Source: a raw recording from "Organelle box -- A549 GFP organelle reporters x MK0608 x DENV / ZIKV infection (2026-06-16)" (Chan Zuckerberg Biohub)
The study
Live human A549 lung adenocarcinoma cells carrying one GFP organelle marker and one mCherry virus reporter are left uninfected or infected with dengue or Zika virus, with MK-0608 (an inhibitor of viral genome replication) or its solvent DMSO, and imaged in 3D.

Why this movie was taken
It is one of 16 fields of well D1 (dengue virus plus 30 uM MK-0608), in a set crossing infection with drug; other wells hold uninfected cells with either DMSO or drug, and infected cells with DMSO. Top left: GFP-SEC61B, endoplasmic reticulum. Top right: label-free phase, one plane. Bottom left: mCherry pAL40, a dengue infection sensor; from general knowledge, such sensors are anchored in the endoplasmic reticulum and move into the nucleus once the viral protease cuts them. Bottom right: merge, GFP green, mCherry magenta. Four frames, 0, 6, 12 and 18 h after the first, which was a few hours after virus was added; virus dose not given. 0.353 µm per pixel. GFP is a maximum projection that may miss some depth; gamma is 0.7, bright parts can saturate, and bleaching, drift and focus are uncorrected. Cells can move, divide or detach unseen between frames.

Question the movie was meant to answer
In dengue-infected cells given MK-0608, do sensor location, endoplasmic reticulum or cell shape and number change over 18 h, and if so how?

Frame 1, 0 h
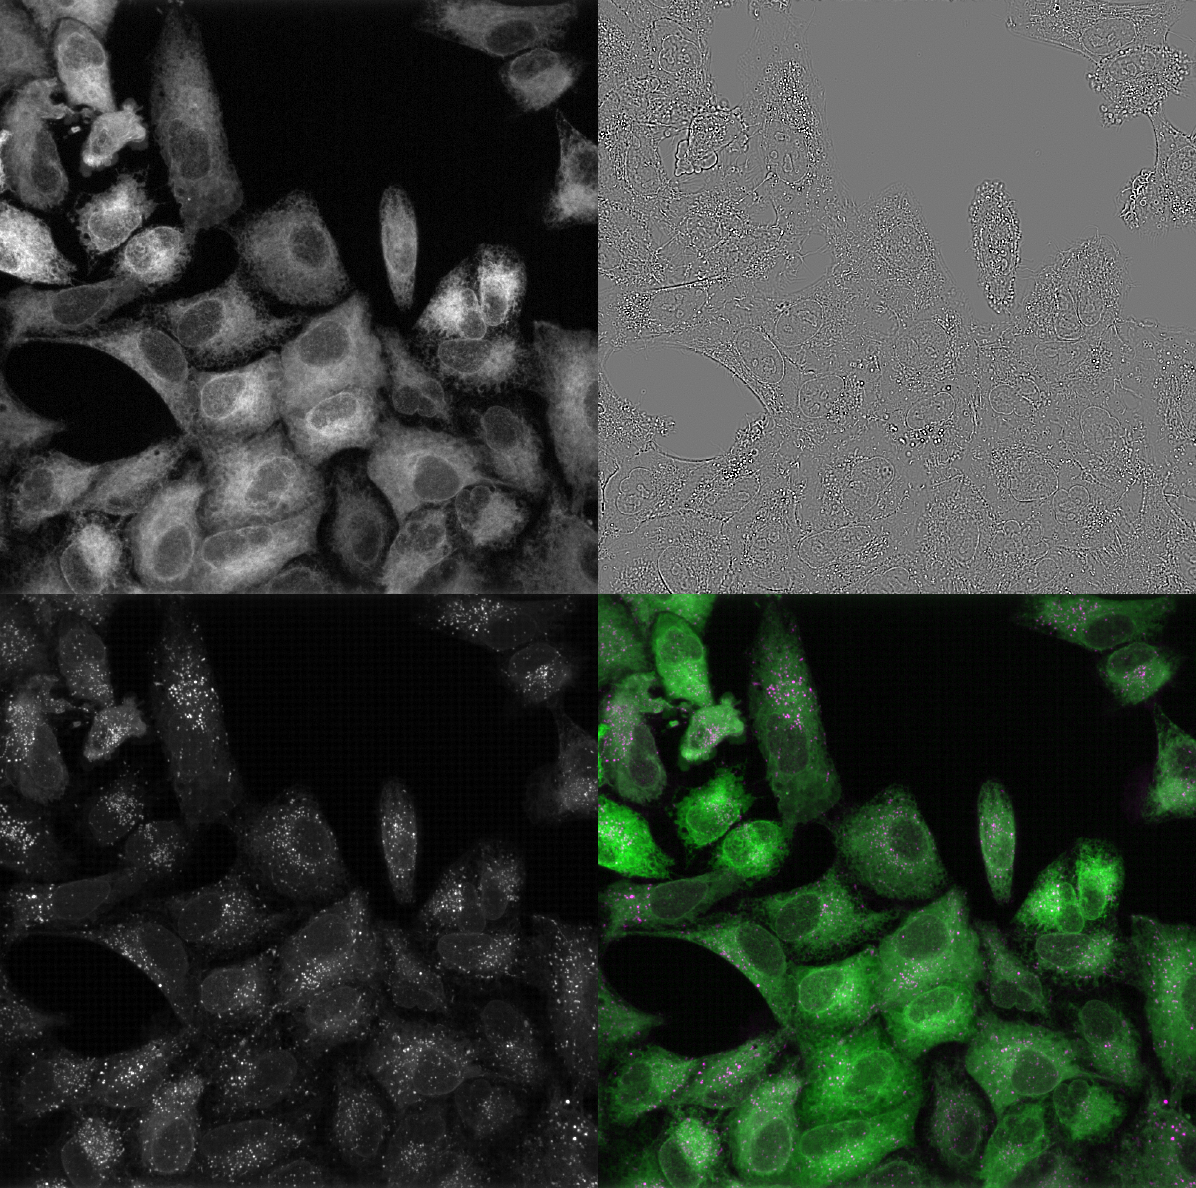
These A549 cells make their membrane and secretory proteins on the endoplasmic reticulum (ER), the membrane dengue virus takes over. From other work, dengue enters by endocytosis, its genome is translated at the ER into one polyprotein, and the viral NS2B-NS3 protease cuts it on the cytosolic side before NS5 copies the RNA in remodelled ER membrane. MK-0608, a nucleoside analogue, should stop the copying but not entry or the first round of translation. The experiment therefore asks whether enough protease ever accumulates to free the sensor into nuclei.

At this early stage the cells show no sign of that cleavage. The sensor is faint over the cytoplasm and around nuclear rims, and no nucleus is clearly brighter than its surrounding cytoplasm. Its bright dots, often clustered beside the nucleus, are probably sensor or mCherry in lysosomes or aggregates, not viral factories. SEC61B marks a continuous ER, from the nuclear envelope through dense perinuclear sheets to a lacy periphery, with expression differing between cells. Most cells are spread in a patchy sheet with open spaces; a few are compact, and one, irregular and shrunken, looks stressed. Intact sensor cannot separate uninfected cells from recently infected or drug-blocked ones.

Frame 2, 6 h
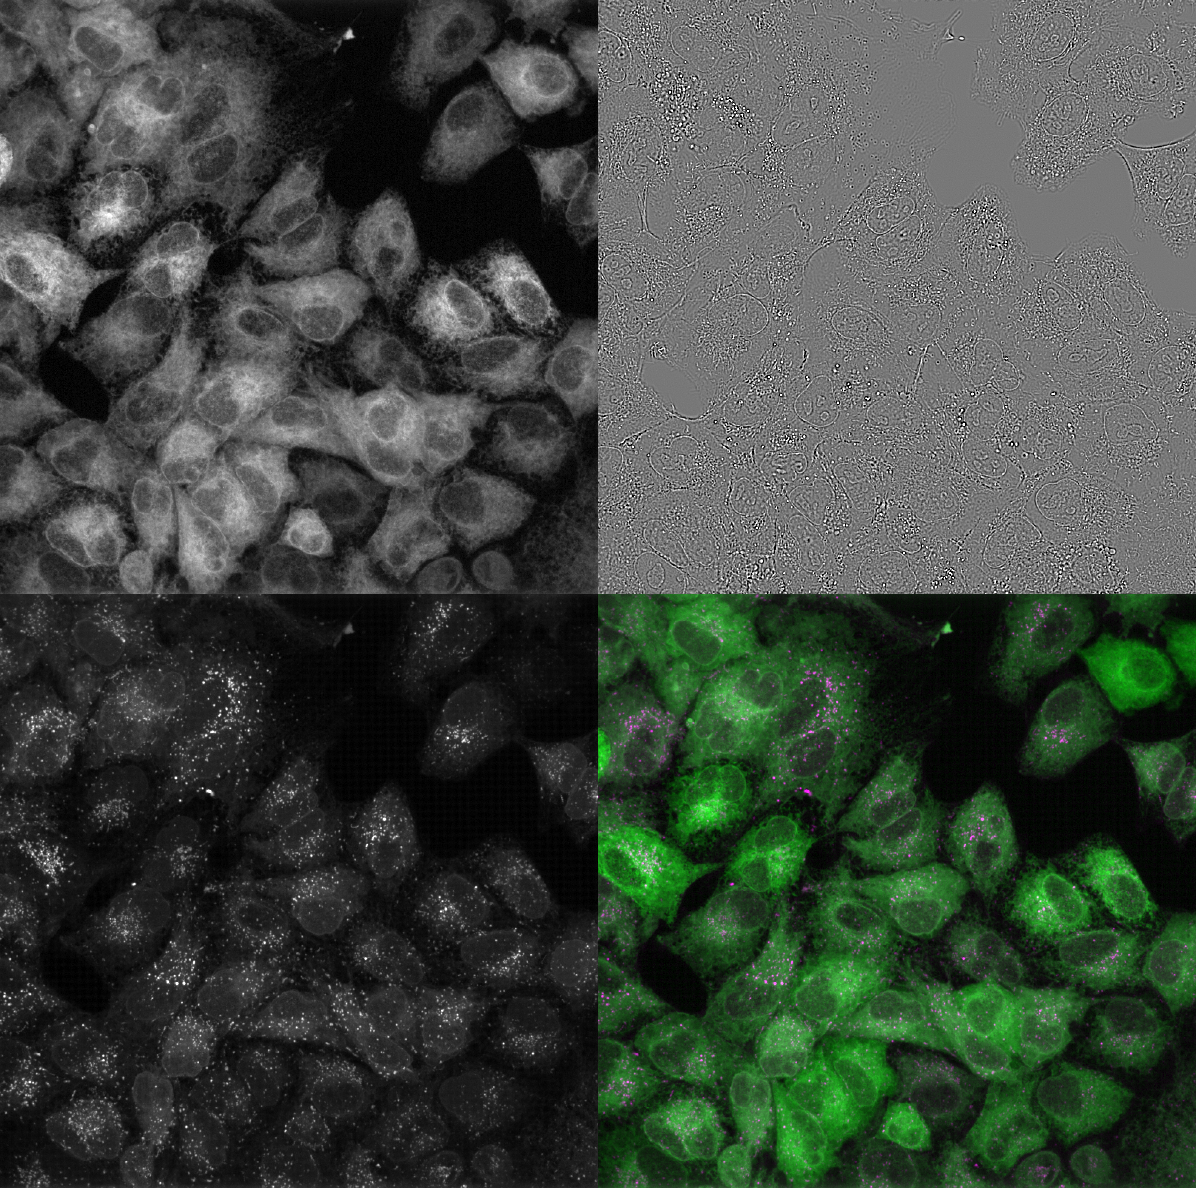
The cells are filling the open space while the sensor still gives no convincing sign of viral protease activity. More cells occupy the field, the oval gap has shrunk, and a broad, thin cell has spread into the upper clearing. Closely apposed cells with similar nuclei, such as the pair at the edge of that clearing, are probably recent daughters, so division probably contributes alongside migration, though six hours between frames hides both. The isolated spindle cell and the shrunken cell can no longer be identified; they may have spread, moved or detached.

The sensor remains in cytoplasmic dots and faint nuclear rims. A few nuclei look weakly filled, mostly in compact cells where SEC61B signal also overlies the nucleus, so overlapping ER in thick cells is a likelier reading than cleavage. SEC61B still marks intact envelopes and a lacy periphery without obvious collapse. This fits blocked replication, but also low infection or too little time for protease to accumulate.

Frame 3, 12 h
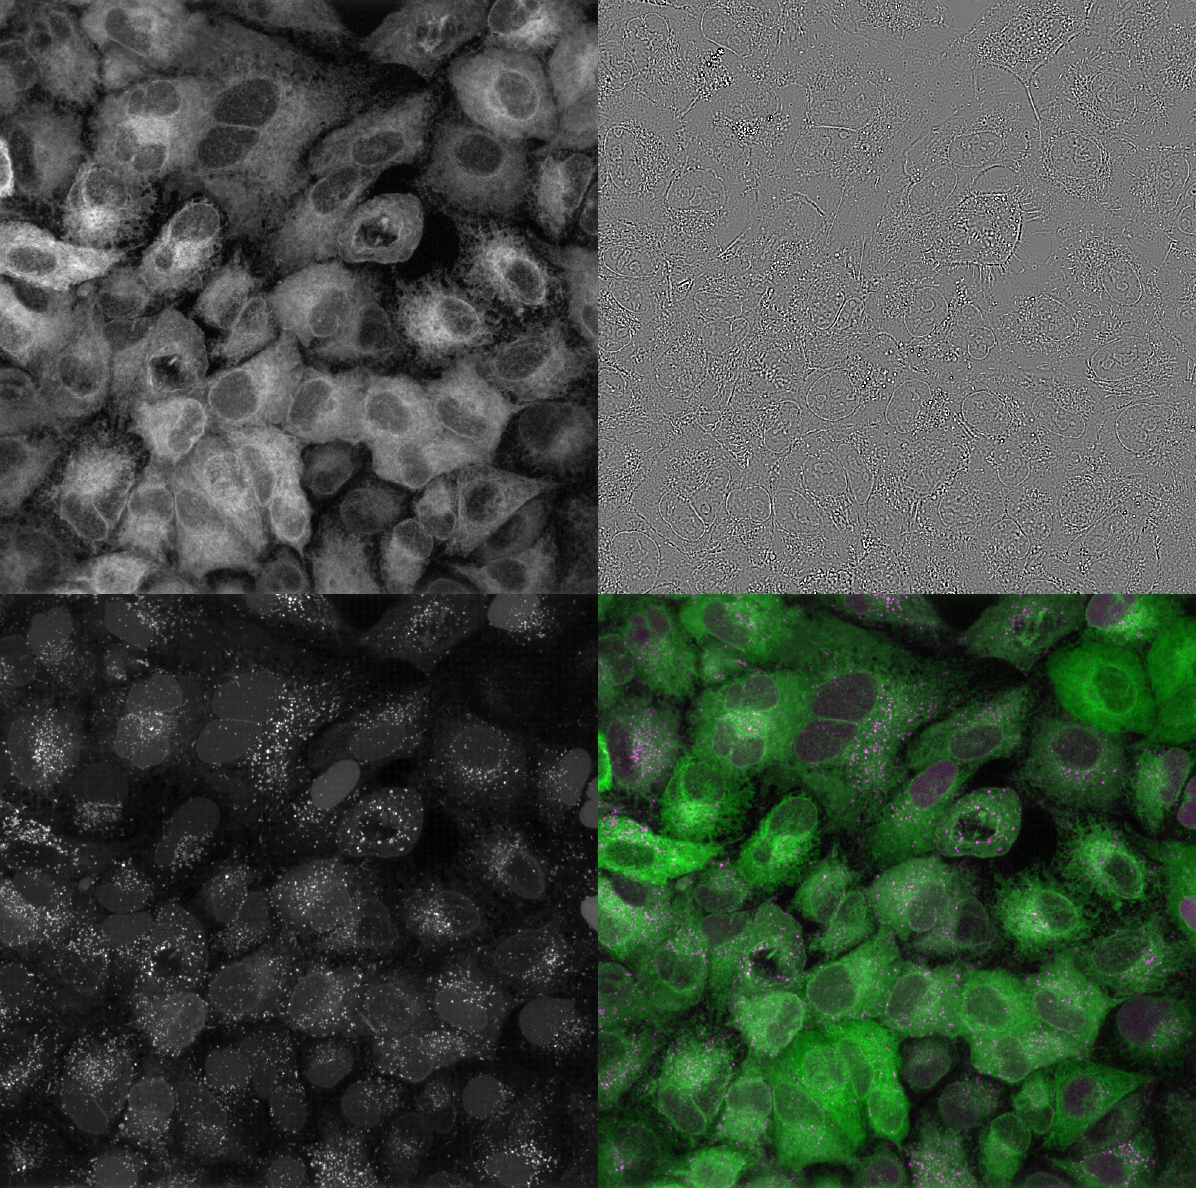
Dengue protease is now probably active in a subset of cells despite MK-0608. Many nuclei carry weak, smooth mCherry and a few carry it strongly: one elongated nucleus beside a rounded cell, and several at the margins of the field, one brighter still. In the two touching nuclei of the broad, thin cell the fill is weak but real. They were no brighter than their cytoplasm at 6 h and have gained roughly 45% mCherry while SEC61B over them stayed low and steady, so overlying ER cannot explain the gain; freed sensor entering the nucleus can. Uninfected cells of the same set, with drug or with DMSO, show no such filling at this time, which points to the virus. An infected field given DMSO already has most nuclei brightly filled, so the drug has probably slowed viral gene expression without stopping it. Translation of incoming genomes or residual copying could supply the protease. Nuclei without signal are not proof of protection, since some cells barely express the sensor.

The cells are also dividing: two, including the rounded one with retraction fibres, have ER and sensor dots pushed outward around an irregular clear centre, as expected around mitotic chromosomes. In a third, near the upper clearing, ER lies between separate dark bars, probably chromosome sets moving apart. Division and spreading have nearly closed the gaps, while interphase ER stays lacy, without obvious collapse.

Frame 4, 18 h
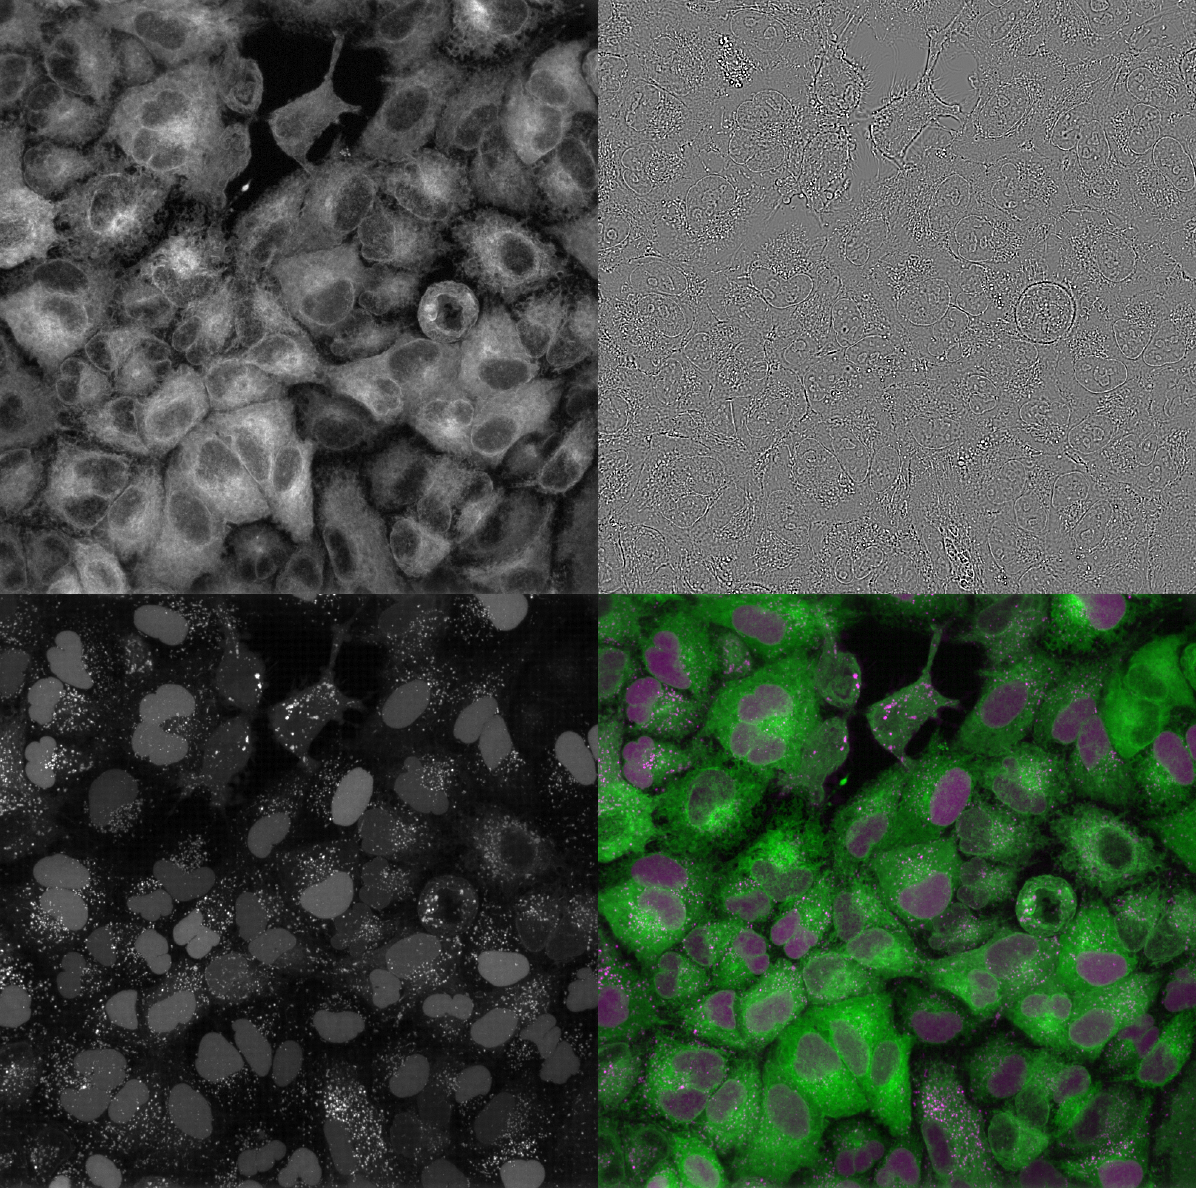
The sensor has now entered most nuclei, so dengue protease is very probably active despite MK-0608. Roughly four in five of the nuclei that can be outlined are clearly brighter than their cytoplasm. The cell with two lobed nuclei and the tight trio with strong SEC61B, both traceable from 12 h, have gained smooth nuclear mCherry, and their nuclei exclude most SEC61B, so overlying ER is not the cause. A spiky-edged cell keeps mCherry in its cytoplasm around a dark nucleus, so entry is not universal. Uninfected cells of the same set, with or without drug, still keep the sensor out of their nuclei, so infection, not drug, crowding or time, best explains the entry. An infected DMSO field reached this stage by 12 h and now has nuclei nearly twice as bright, consistent with delayed and weakened viral gene expression. Incomplete inhibition is plausible: reported half-inhibitory doses of this nucleoside for several flaviviruses are 5-15 µM (PMC4862633), not far below 30 µM. Protease made from incoming genomes could add to it.

The interphase ER stays continuous, without the dense mass beside the nucleus that SEC61B shows in most infected DMSO cells; flaviviruses concentrate ER there as replication compartments (PMC10754076), so the drug may hold back that step more than sensor cleavage. One rounded cell, its ER and sensor cleared from the centre, is probably in mitosis. The broad, thin cell can no longer be identified. A gap has opened there around a branched, retracted cell, with two more contracted cells along its edge; in all three the sensor is spread through the cell body with coarse clumps, so local retraction, perhaps from stress, now accompanies division.

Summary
These A549 cells test whether dengue protease can accumulate when MK-0608 should block genome copying. Incoming viral RNA can still be translated at the ER, and the resulting protease should free the ER-anchored sensor to enter nuclei. At 0 h the sensor lay in cytoplasmic dots, faint ER and nuclear rims. At 6 h it remained there; a few weakly filled nuclei are explicable by overlying ER and match uninfected cells. By 12 h many nuclei carried weak, smooth mCherry and a few were bright. By 18 h roughly four in five were filled, often strongly, including lobed nuclei and a tight trio that largely excluded SEC61B. Uninfected fields, with drug or DMSO, never showed this filling, so viral protease is the likely cause. The interphase ER stayed continuous from envelope to lacy periphery. Cells spread and became more numerous, covering about 63% of the field at 0 h, 81% at 6 h and 94% from 12 h, with probable mitoses at 12 and 18 h. At 18 h a new gap held one retracted cell and was bordered by two more.

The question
Sensor location changes clearly: cytoplasmic at 0 and 6 h, nuclear in many cells at 12 h and in most at 18 h. A second field of this well agrees. ER distribution shows no obvious collapse or large rearrangement, although this projection cannot exclude fine viral membrane remodelling. More cells occupy the field and interphase cells become more crowded; rounding fits mitosis, while retraction at 18 h is local. Migration prevents this count from measuring proliferation. This movie alone cannot show the drug's effect, but the comparison fields suggest it. In one infected DMSO field some nuclei fill by 6 h and most by 12 h, ending nearly twice as bright. Most of those cells also gather SEC61B into a dense mass beside the nucleus, like the perinuclear replication compartments known in flavivirus infection (PMC10754076), which is absent here and in uninfected fields. MK-0608 therefore probably delays and weakens infection, by about 6 h on this sensor, without abolishing it. With one well per condition and one infected DMSO field checked, replicate wells are needed.

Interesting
1. Several nuclei are lobed or closely paired, conspicuously at 18 h but some already at 0 h. Uninfected cells have them too, with and without drug, so neither virus nor drug is required; they are probably an A549 trait or a product of failed division. Whether infection makes them commoner is uncounted. Count them in all four conditions and follow DNA-labelled cells every few minutes.

2. Cytoplasmic mCherry dots persist as nuclei fill, even in infected DMSO cells whose other cytoplasmic sensor has cleared, and are present without infection. They may be a lysosomal or aggregated pool that the protease cannot reach. I am confident they persist and do not need virus, but unsure what they are. Test with LysoTracker, immunoblots for cut and intact sensor, and a cleavage-resistant sensor.

3. Nuclear entry is widespread yet uneven. The spiky-edged cell at 18 h keeps cytoplasmic sensor around a dark nucleus, so it may be uninfected or low in protease. A SEC61B-bright cell near the upper edge stays almost without mCherry at 6 and 12 h, and probably at 18 h, arguing against GFP bleed-through but probably reflecting missing sensor. I am moderately sure; stain NS3 and viral RNA in the same cells.

